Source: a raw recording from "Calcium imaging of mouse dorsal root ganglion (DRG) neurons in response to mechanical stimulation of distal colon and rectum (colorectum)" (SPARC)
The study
The authors image dorsal root ganglia (DRGs) ex vivo, still connected to the colorectum, while applying mechanical stimuli (distension, mucosal shear) and chemicals to the gut, to characterise colorectal sensory neurons and locate them across ganglia.

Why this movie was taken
It is one of many recordings made to survey responses ganglion by ganglion; nobody chose it for what it shows, and it may be uneventful. T13 DRG, male mouse, 20.7 weeks, zymosan group; the file name indicates mucosal shear (fluid flow along the colorectal lining). VGLUT2 sensory neurons express GCaMP6f (brighter when calcium rises); only a small share serve the colon. Widefield. Top: fluorescence as deposited, reduced in size. Bottom: same field, aligned, each spot's rise over its baseline relative to its surroundings (black none, white 7%), lightly smoothed; it hides field-wide changes, and focus shifts, movement or debris can light it up. Rings or crescents there when tissue shifts are probably dust on the optics. 175 frames, 0 to about 35 s (timed from this mouse's other recordings); one frame in 12 kept, so brief events can be missed. Stimulus onset and scale not recorded.

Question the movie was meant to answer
Do any neurons in this ganglion change their calcium signal during a mucosal shear recording, and if so which, when and for how long?

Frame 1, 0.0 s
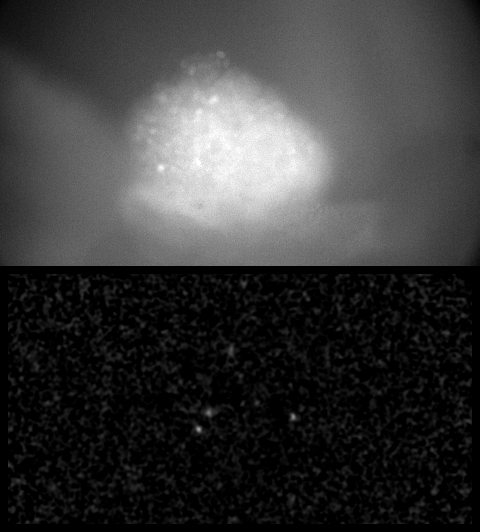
The T13 ganglion holds the cell bodies of sensory neurons, each sending one axon branch to the periphery and another toward the spinal cord. Most VGLUT2 neurons here are expected to serve skin, muscle or other viscera, so only a few should have endings in the colon. If flow along the mucosa deforms those endings, mechanically gated channels can depolarise them. The resulting spikes can invade the soma, open voltage-gated calcium channels and brighten GCaMP6f within a fraction of a second, with a slower decay as calcium is cleared. Zymosan, an inflammatory agent, may have sensitised some afferents, but this one recording cannot test that.

Now the ganglion is mostly quiet, its crowded somata merging into a haze of resting and out-of-focus fluorescence. Three small spots already sit a few percent above their baselines: two neighbours in the middle of the ganglion and one toward its tapered side, with a fainter fourth near the upper edge. At least two coincide with bright, soma-like points, so these neurons are probably carrying raised calcium, from ongoing firing or an earlier event; a focus difference remains possible. The brightest soma shows no such rise, so its brightness probably reflects high indicator or resting calcium. With onset unknown, none of this can be assigned to shear.

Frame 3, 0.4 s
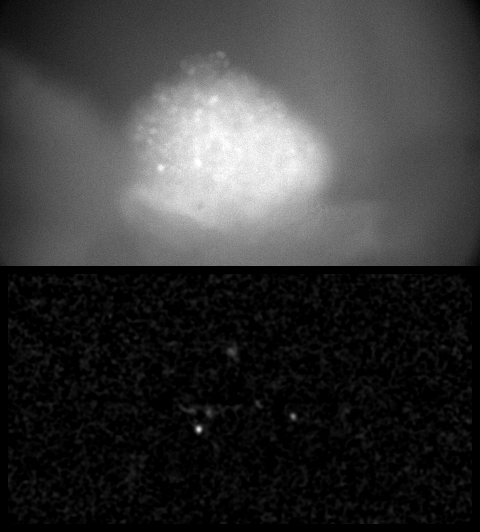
One neuron in the middle of the ganglion, the lower of the central pair, is raising its calcium further. Its GCaMP6f signal climbs steadily over 0.4 s, and its soma also stands out more in the raw fluorescence. A compact rise on this timescale, while the neighbouring somata stay dark, fits spikes invading one cell body and admitting calcium faster than pumps and buffers remove it. A whole-ganglion focus change should have brightened other sharp somata too.

The cell toward the tapered side holds or slightly loses its signal, perhaps because calcium is being cleared after earlier firing. The faint upper spot persists without a clear trend.

The upper member of the central pair now looks less like a neuron than I suggested: it fades as a thin streak appears across it, more like dust or slight tissue movement than a soma. Whether the rising cell responds to shear or fires spontaneously remains unknown.

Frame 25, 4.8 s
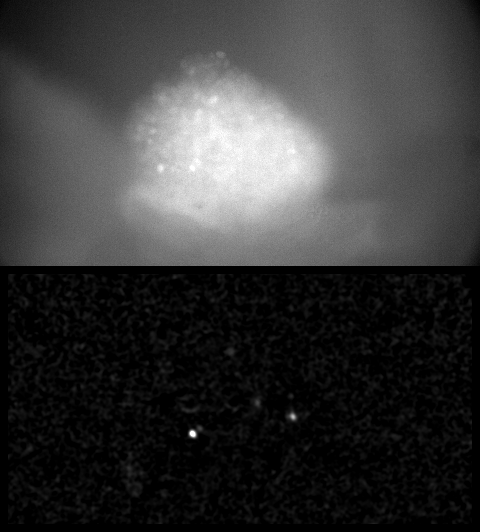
A second neuron, touching the first or nearly so, is now loading calcium while the first clears its own and then briefly fires again. The first cell's GCaMP6f signal falls from its 0.4 s level to about a quarter by 3 s, as expected if firing stopped and pumps and buffers took over. It then partly rebounds, peaking near 3.8 s, and has largely decayed by 4.8 s. The rebound is not glow from its neighbour, which stays bright throughout that decay. The neighbour emerges around 1.8 to 2.6 s, reaches the top of the scale by about 4 s and stays there as a distinct bright soma. A climb of a second or more suggests repeated spikes whose calcium adds up.

The neuron toward the tapered side rises again more modestly, while the upper spot fades. Separate inputs could drive the central pair, but the rebound coincides with the neighbour's steepest climb. Indirect coupling through satellite glia, seen by dye injection in mouse DRG (PMC9916822), is possible but untested here. A link to shear remains unproven.

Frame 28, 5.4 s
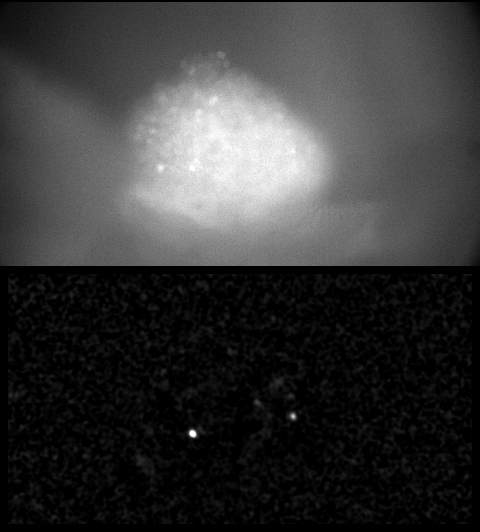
The second central neuron keeps its calcium high, while the first nears the end of its recovery. The second cell's GCaMP6f rise has stayed level for more than 1 s, about 10% of the local fluorescence above its starting contrast; the unclipped fluorescence shows no hidden climb or decline. Because the neighbour cleared most of its calcium in two or three seconds, this plateau probably reflects continued spiking that balances extrusion.

The neuron toward the tapered side finishes its slow climb, peaking near 5.1 s, and then starts to fall. This looks like a further short increase in firing followed by clearance. Somata that never respond keep the same contrast over this interval, so focus does not explain either time course. Very weak spots near the tapered-side cell are too faint to call responses. No wider recruitment is visible, so activity remains confined to a few cells, with no demonstrated link to shear.

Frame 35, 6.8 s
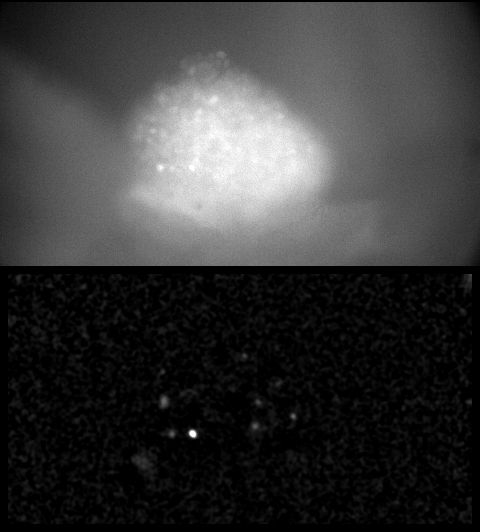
Several more neurons start to load calcium. From about 6.0 to 6.4 s, compact GCaMP6f rises build at one soma beside the active central neuron on the side of the brightest soma, at one further up that flank, and more weakly at one midway toward the tapered side. The first two gain several percent over their surroundings by 6.8 s, whereas neighbouring somata that never respond keep their contrast. I therefore favour spiking over a focus shift for these two; the midway spot remains a candidate. Another faint rise begins near the upper edge. Onsets within about 0.4 s of each other could mean a shared input, such as shear reaching several endings, or coincidence among spontaneously active cells.

The second central neuron stays high, now almost 3 s after reaching its plateau, which strengthens the case for sustained spiking. The tapered-side neuron keeps dimming, probably clearing calcium as its firing slows. A diffuse patch at the ganglion's margin fluctuates without soma-like shape and is probably debris or loose tissue.

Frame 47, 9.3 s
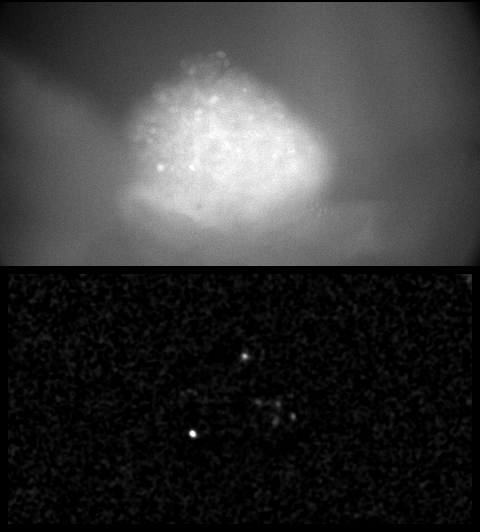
A neuron near the upper edge of the ganglion is now loading calcium. Its GCaMP6f signal climbs from barely visible at 6.8 s to clearly raised by about 8.4 s, then holds, and a small point-like soma appears at the same place in the raw fluorescence. It lies beside, not on, the upper spot that faded earlier, so it is a different source. A rise over more than a second followed by a plateau suggests repeated spiking, with calcium entry now roughly matching clearance.

The soma beside the second central neuron peaks near 7.4 s and falls within about 1 s; the one up the flank holds to about 8.2 s before fading. Their different decays, with no matching change in quiet neighbours, fit two short bouts of firing better than one focus shift.

The second central neuron remains at its plateau. The tapered-side neuron holds at a moderate level, and a new neighbour of it climbs slowly from about 7 s, probably another neuron beginning low-rate firing. These staggered time courses give no sign of one shared shear onset.

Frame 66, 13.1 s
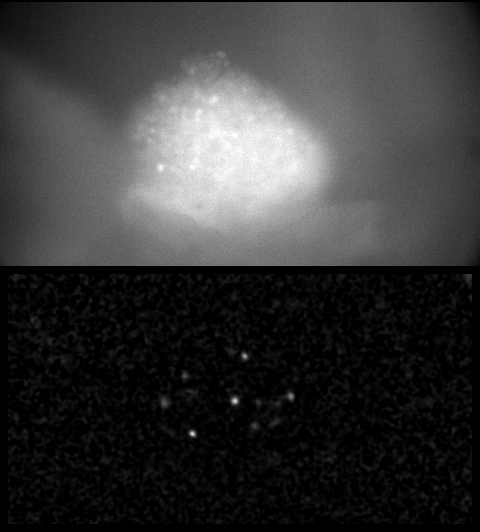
A previously quiet neuron is now loading calcium, while the second central neuron finally begins to clear its own. The new cell lies between that neuron and the tapered-side group. Its GCaMP6f signal emerges near 11 s, is clear by 11.9 s and still climbs at 13.1 s, when a distinct soma stands out in the raw fluorescence. A climb of about two seconds suggests repeated spikes adding calcium.

The second central neuron leaves its plateau between about 10.5 and 11.5 s and declines slowly, probably because firing has slowed and extrusion exceeds entry. The soma beside it fires a second brief transient near 10.2 s. On the tapered side, the slowly climbing neighbour peaks near 10.5 s and stays raised until about 12.5 s, while the first tapered-side neuron clears most of its calcium.

The upper neuron dims slightly. At 13.1 s a weak compact rise up the flank is about half a second old, and one tapered-side soma jumps within 0.4 s, faster than a slow focus drift. Activity still passes between cells at different times, and its link to shear remains unknown.

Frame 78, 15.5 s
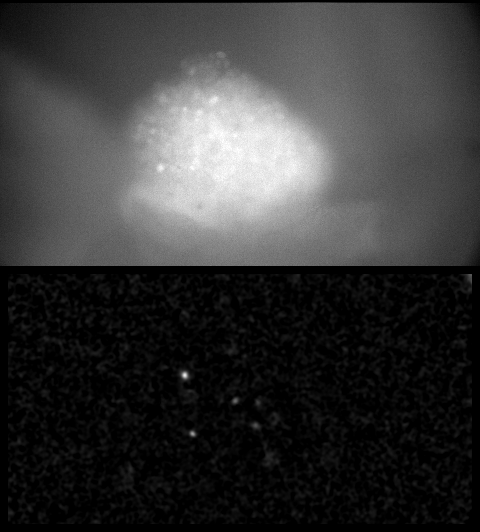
A neuron up the flank on the brightest-soma side is now loading calcium, while several others clear theirs. Its GCaMP6f signal climbs from faint at 13.1 s to the strongest in the ganglion by about 15 s, and a distinct point-like soma appears there in the raw fluorescence. A rise lasting 2 s suggests repeated spikes adding calcium.

The neuron between the central pair and the tapered side peaks near 13.5 s, then loses up to about half its rise by 15.1 s but stays clearly raised, so its firing has probably slowed rather than stopped. The upper neuron drops over a similar time, whereas the second central neuron declines more slowly, perhaps because some spiking continues.

The lower flank soma that brightened near 7 s does so again, peaking at about 14 s and fading by 15 s. The tapered-side soma that jumped at 13.1 s is dark again by about 14.3 s. Both return to baseline while quiet neighbours keep their contrast, as expected of short bouts followed by clearance. Activity remains sparse and staggered, with no common onset that would point to shear.

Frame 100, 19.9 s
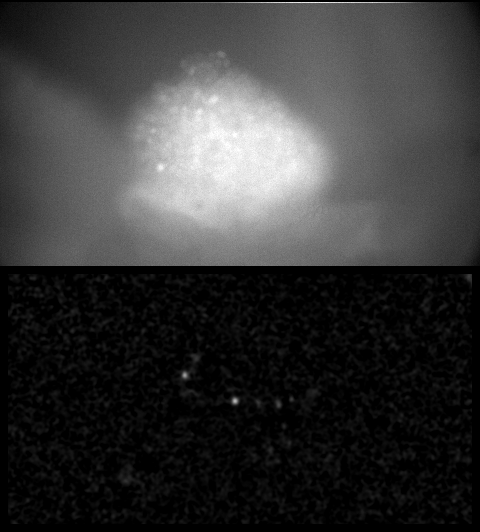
Activity shifts between neurons again: the middle neuron that loaded calcium around 13 s reloads, while one toward the tapered side fires a short-lived transient. The middle cell's GCaMP6f signal, still moderately raised at 15.5 s, dips near 17.7 s, then climbs by about 19.5 s and stays high. Renewed spiking after a pause probably drives this second rise. The tapered-side cell, the one that fired briefly at 13.1 s, builds from faint at 16.3 s to strong at about 17.9 s and is nearly gone by 19.9 s, consistent with another burst followed by clearance. Beside it, the slower tapered-side neuron also reloads from about 16.5 s.

The flank neuron loses part of its peak after 16.3 s but remains raised. The second central neuron nears background around 19 s, completing its long recovery.

Near the upper bright somata, two adjacent cells take turns: one brightens near 16.9 s, its neighbour near 17.5 s, and the first again near 19 s, when the upper-edge neuron also rises weakly. Each transient lasts under about a second at its own fixed place, which fits brief firing better than drifting tissue. Re-firing and staggered timing fit ongoing activity but do not rule out shear.

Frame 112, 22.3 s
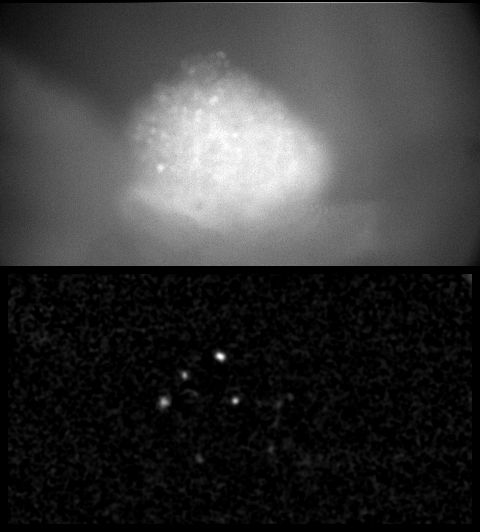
Two neurons load calcium with different kinetics, while two already active cells hold theirs. On the flank on the brightest-soma side, below the flank cell already active, a neuron's GCaMP6f signal emerges at about 20.1 s and builds over 2 s. It is the soma that brightened briefly near 7 and 14 s; now repeated spikes seem to outpace clearance for longer.

Beside the upper bright somata, the two adjacent cells that took turns earlier fire in sequence again. The upper one flashes near 21.2 s and fades within a second, and as it fades the lower one climbs to the display ceiling by 22.3 s. Each stays in its own place, so these are two neurons rather than one displaced by movement. The lower cell's rapid, lasting rise fits a strong burst; the order could reflect a shared input, coupling or chance.

The middle neuron stays high, suggesting continued firing, and the older flank cell slowly dims. One tapered-side neuron stays moderately raised, and a new spot near the ganglion's lower edge is weak. The two main onsets, about 1 s apart, could share a drive, but with stimulus timing unknown this does not establish a shear response.

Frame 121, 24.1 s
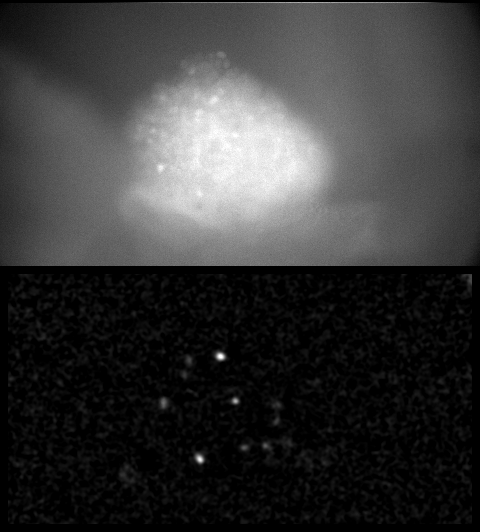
A neuron near the ganglion's lower edge is now loading calcium in two steps. The weak spot I left uncalled at 22.3 s was its start: GCaMP6f rises to a moderate level by 22.9 s, roughly holds until 23.7 s, then jumps close to the display ceiling by 24.1 s as a distinct soma appears in the raw fluorescence. Low-rate spiking followed by a stronger burst would fit, since a focus change should not brighten this one cell so sharply.

The neuron beside the upper bright somata stays at the ceiling for nearly 2 s, so continued firing now seems likelier than a single burst, and the middle cell also holds. Both flank neurons dim, the lower one mostly by 22.9 s, probably as firing slows and calcium is cleared. A faint spot next to the upper flank cell comes and goes.

Between the lower-edge cell and the tapered side, a weak compact rise persists from 22.9 s, a possible recruit. A diffuse patch at the ganglion's margin looks like tissue movement. Onsets remain staggered, with no demonstrated shear link.

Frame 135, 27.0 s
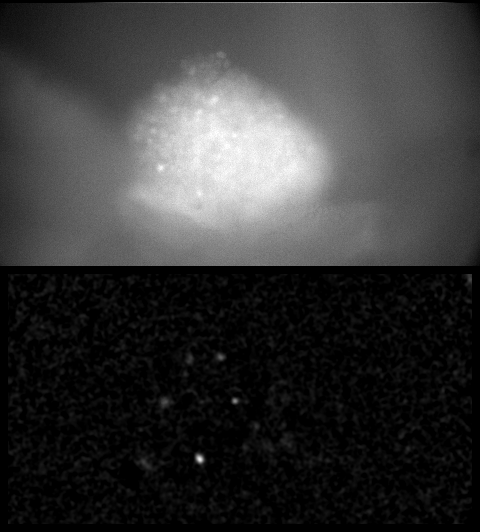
The neuron beside the upper bright somata has probably stopped or sharply slowed its firing, while the lower-edge neuron keeps its calcium high. The upper cell's GCaMP6f signal falls from the display ceiling to a weak level within about 1 s, then sinks almost to background by 26.6 s, as expected when calcium entry ends and pumps and buffers take over. A faint return at 27.0 s, together with a weak spot at the upper-flank site that flickered near 23.8 s, is too small to interpret yet.

The lower-edge cell stays near the ceiling for almost 3 s, with its soma still distinct in the raw fluorescence. Outlasting its neighbour's entire decline, this plateau suggests sustained firing, although slower clearance in this cell could contribute.

The middle neuron loses signal only slowly, and the lower flank neuron holds until about 26.6 s before dimming. The possible recruit toward the tapered side fades without developing into a clear response. No convincing new neuron joins, and the link to shear remains untested.

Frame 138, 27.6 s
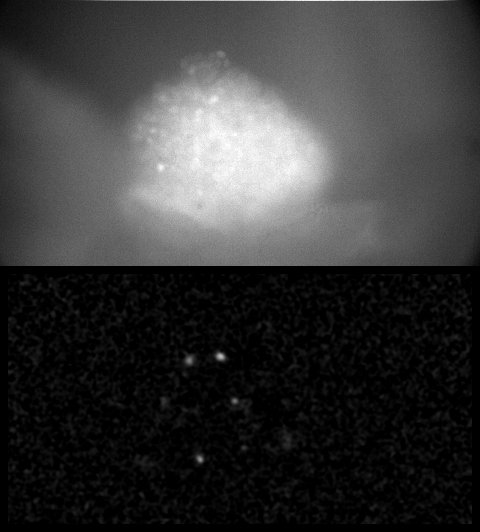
The neuron beside the upper bright somata is probably firing again, about a second after it had nearly cleared its calcium. Its GCaMP6f signal climbs steadily through 0.6 s into a compact, bright spot. A second cell, further along the upper flank, rises with it more modestly and sharpens from a hazy patch. Both brighten exactly where they did earlier, near 22 to 24 s, and quiet somata around them keep their contrast, which favours spiking over movement. The shared onset could mean a common input, though neither cell becomes a clearly distinct new soma in the raw fluorescence.

The lower-edge neuron finally leaves its plateau and loses roughly half its signal by 27.6 s, probably as firing slows and clearance overtakes calcium entry. The middle and lower flank neurons also dim. The field softens slightly at 27.6 s, so focus may exaggerate these losses a little, but that would not produce rises in two cells. Nothing here ties the re-firing to shear.

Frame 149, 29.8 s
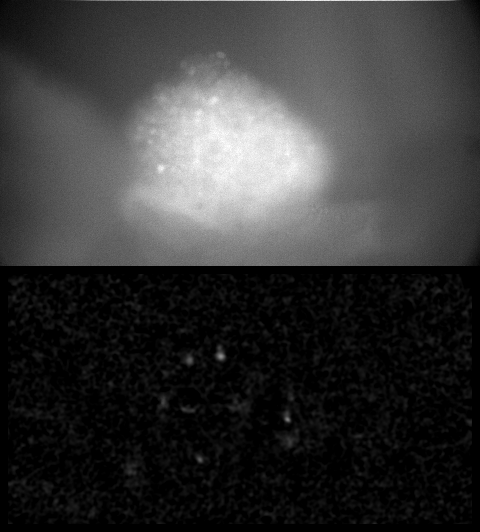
The lower-edge neuron probably fires once more before clearing its calcium: its GCaMP6f signal dips at 28.0 s, recovers by 28.4 to 28.6 s, then falls to a weak remnant by 29.8 s. Quiet somata around it do not dip with it, so a pause and a last burst of spikes explain this better than movement.

The neuron beside the upper bright somata peaks near 28.0 s and drops to a moderate level, consistent with slowing spikes. The cell touching it, which flashed near 17.5 and 21.2 s, fires again: it builds from about 28.4 s, peaks near 29.2 s and is fading by 29.8 s. Their partner along the upper flank holds for over a second before dimming, so these cells no longer follow one time course. The middle neuron clears most of its calcium, ending a rise that began near 11 s.

A tapered-side spot builds from about 29.0 s, perhaps a neuron beginning to load calcium, though diffuse patches beside it keep it a candidate. The whole field, including tissue-free background, dims slightly from 29.2 s, an illumination change that hides no calcium event. Nothing ties these changes to shear.

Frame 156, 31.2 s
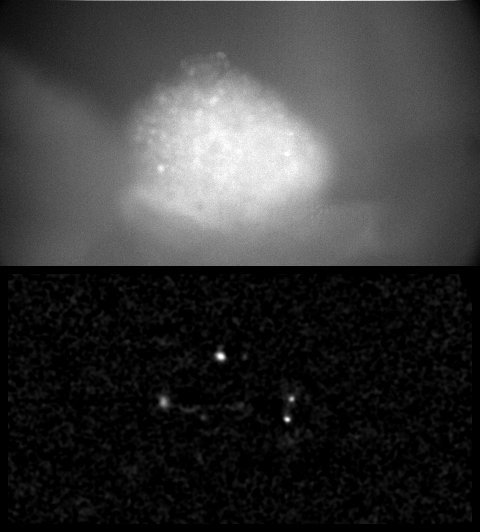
Two neighbouring neurons toward the tapered side are now loading calcium. The lower, which I left as a candidate at 29.8 s, keeps its compact GCaMP6f signal and climbs close to the display ceiling by 31.2 s. The upper emerges around 30.0 s and rises more modestly. Distinct somata appear at both places in the raw fluorescence while the diffuse patch beside them fades, so I now favour repeated spiking over tissue shift.

The neuron beside the upper bright somata fires again: its signal jumps between 30.2 and 30.6 s, then holds near the ceiling. Its partner of 27.6 s along the upper flank fades almost to background meanwhile, which further weakens the idea of one shared input. The lower flank neuron on the brightest-soma side reloads to a moderate level by about 30.6 s. It is as compact as the other active somata and sits where it brightened near 7, 14 and 22 s, so it is probably a neuron firing again, not the dust-like arc nearby.

The lower-edge neuron finishes clearing its calcium. Overlapping rises could share a drive, but nothing identifies it as shear.

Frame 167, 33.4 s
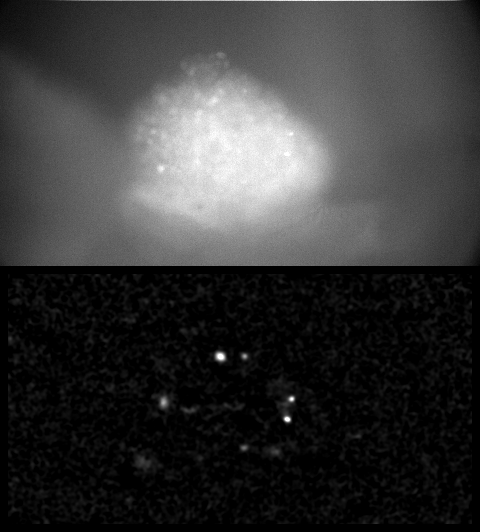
Several neurons hold raised calcium together, each on its own time course. The cell beside the upper bright somata stays at the display ceiling for almost 3 s. Since it previously fell from that level within about 1 s, this plateau probably needs continued spiking. The lower tapered-side neuron also stays at the ceiling, while its upper neighbour climbs gradually to near it, as if calcium entry still exceeds clearance. Similar numbers of cells overlapped near 13, 18 and 23 s, so this is not a switch to a new, more synchronous state.

The upper-edge neuron, which was active from about 7 to 14 s, reloads to a moderate level between 31.2 and about 32.2 s, then roughly holds. It lies on the opposite side of the bright cell from the 27.6 s partner, which stays near background. It starts about a second after the bright cell's latest jump, so a shared input is possible but not synchronous.

The lower flank neuron keeps its calcium raised. Toward the lower edge, the site of the possible recruit of 22.9 s brightens again within about 0.6 s just before 33.4 s, perhaps a neuron re-firing. None of this identifies shear.

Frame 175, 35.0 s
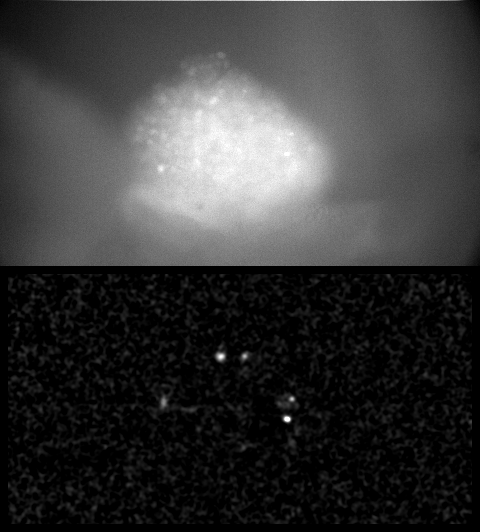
The lower tapered-side neuron keeps its calcium high as the recording ends: its GCaMP6f signal has stayed near the display ceiling for almost 4 s, which probably needs continued spiking. Its upper neighbour dims from about 34.3 s, so the pair no longer share a time course; slowing spikes and clearance would explain this. The neuron beside the upper bright somata holds until 34.8 s and is slightly weaker at 35.0 s, though that last frame is noisier. The upper-edge neuron dips near 34.2 s and recovers by 34.8 s, as if firing pauses and resumes.

The weak lower-edge spot fluctuates and remains above its baseline, a possible low-rate recruit, while the diffuse marginal patch fades. The lower flank neuron loses part of its signal but is still raised.

Over the 35 s, then, a minority of neurons raised calcium for anything from under one second to about 18 s, many repeatedly and with mostly staggered onsets. That could be spontaneous firing or uneven mucosal input; without stimulus timing, none can be called a shear response.

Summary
DRG neurons carry signals from peripheral endings. Spikes that invade the soma open calcium channels and brighten GCaMP6f, and pumps and buffers then clear the calcium. Most somata in this ganglion stayed near baseline, while a minority loaded calcium at staggered times.

- One central neuron was raised from the start, mostly cleared by 3 s and fired again near 3.8 s. Its neighbour rose from about 1.8 s, held a plateau from 4 to about 10.5 s and recovered by about 19 s.
- An upper neuron was active from about 7 to 14 s and again from 31 s; a flank neuron from 13 to 27 s; the middle neuron from 11 to about 29 s.
- A lower flank neuron rose near 7, 14, 22 and 31 s.
- A lower-edge neuron was active from about 22 to 29.8 s.
- A cell beside the upper bright somata fired near 17, 19, 22, 27.6 and 30.6 s; the cell touching it flashed near 17.5, 21.2 and 29.2 s.
- On the tapered side, one neuron was raised until about 10 s, one fired briefly near 13 and 18 s, one was raised around 8 to 13 and 17 to 25 s, and two rose from about 29 to 30 s.

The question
The movie answers this partly. Yes, some neurons change their calcium signal: about fifteen to eighteen compact, fixed-position sources, the weakest of them candidates. The clearest are the second central neuron (6.8 s frame; about 16 s), the middle neuron (19.9 s frame; about 18 s), the flank neuron (15.5 s frame; about 14 s), the lower-edge neuron (27.6 s frame; about 8 s), the cell beside the upper bright somata (22.3 and 35.0 s frames; repeated) and the lower tapered-side neuron (35.0 s frame; still active at the end). Somata that do not respond show no matching pulses, so focus or movement does not explain these rises. Whether shear drove any of them is unanswered: its onset is unknown and no common onset appears. In a recording of the same focal plane named as probable distension, five of these sites also brightened, including the second central neuron, so that activity is not specific to shear. Those cells could fire spontaneously or respond to both stimuli, as muscular-mucosal colorectal afferents do (PMC6513768).

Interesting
1. *Sustained and repeated activity.* Single somata held high calcium for many seconds, and several rose again. This could be spontaneous firing, inflammatory sensitisation or slow clearance. In a similar preparation GCaMP6f resolved single spikes up to 4 Hz but not reliably at 8 Hz (PMC6513768), so a plateau could be faster firing. I am fairly sure of the time courses but unsure of the cause. Recordings without flow, in zymosan and control mice, and lidocaine on the nerve, which silenced inflammation-driven activity in another DRG (PMC11017743), would separate these.

2. *Neighbours active in sequence.* The second central neuron climbed as the adjacent one cleared and then rebounded, and the pair near the upper bright somata took turns twice; two tapered-side neurons overlapped. This could be chance, shared input or coupling through satellite glia (PMC9916822). Simultaneous firing of adjacent neurons is described in nerve-injured ganglia (PMC12140901), but these pairs mostly alternate. Confidence is low with so few pairs. Testing pair timing against shuffled positions, then applying gap-junction blockers, would help.

3. *A bright soma without a clear transient.* The brightest soma stayed about a quarter brighter than its surroundings throughout. It may express much indicator, hold high resting calcium or be unhealthy. I am fairly sure it stayed steady, but the cause is a guess. High-potassium depolarisation and a ratiometric calcium dye would distinguish these.

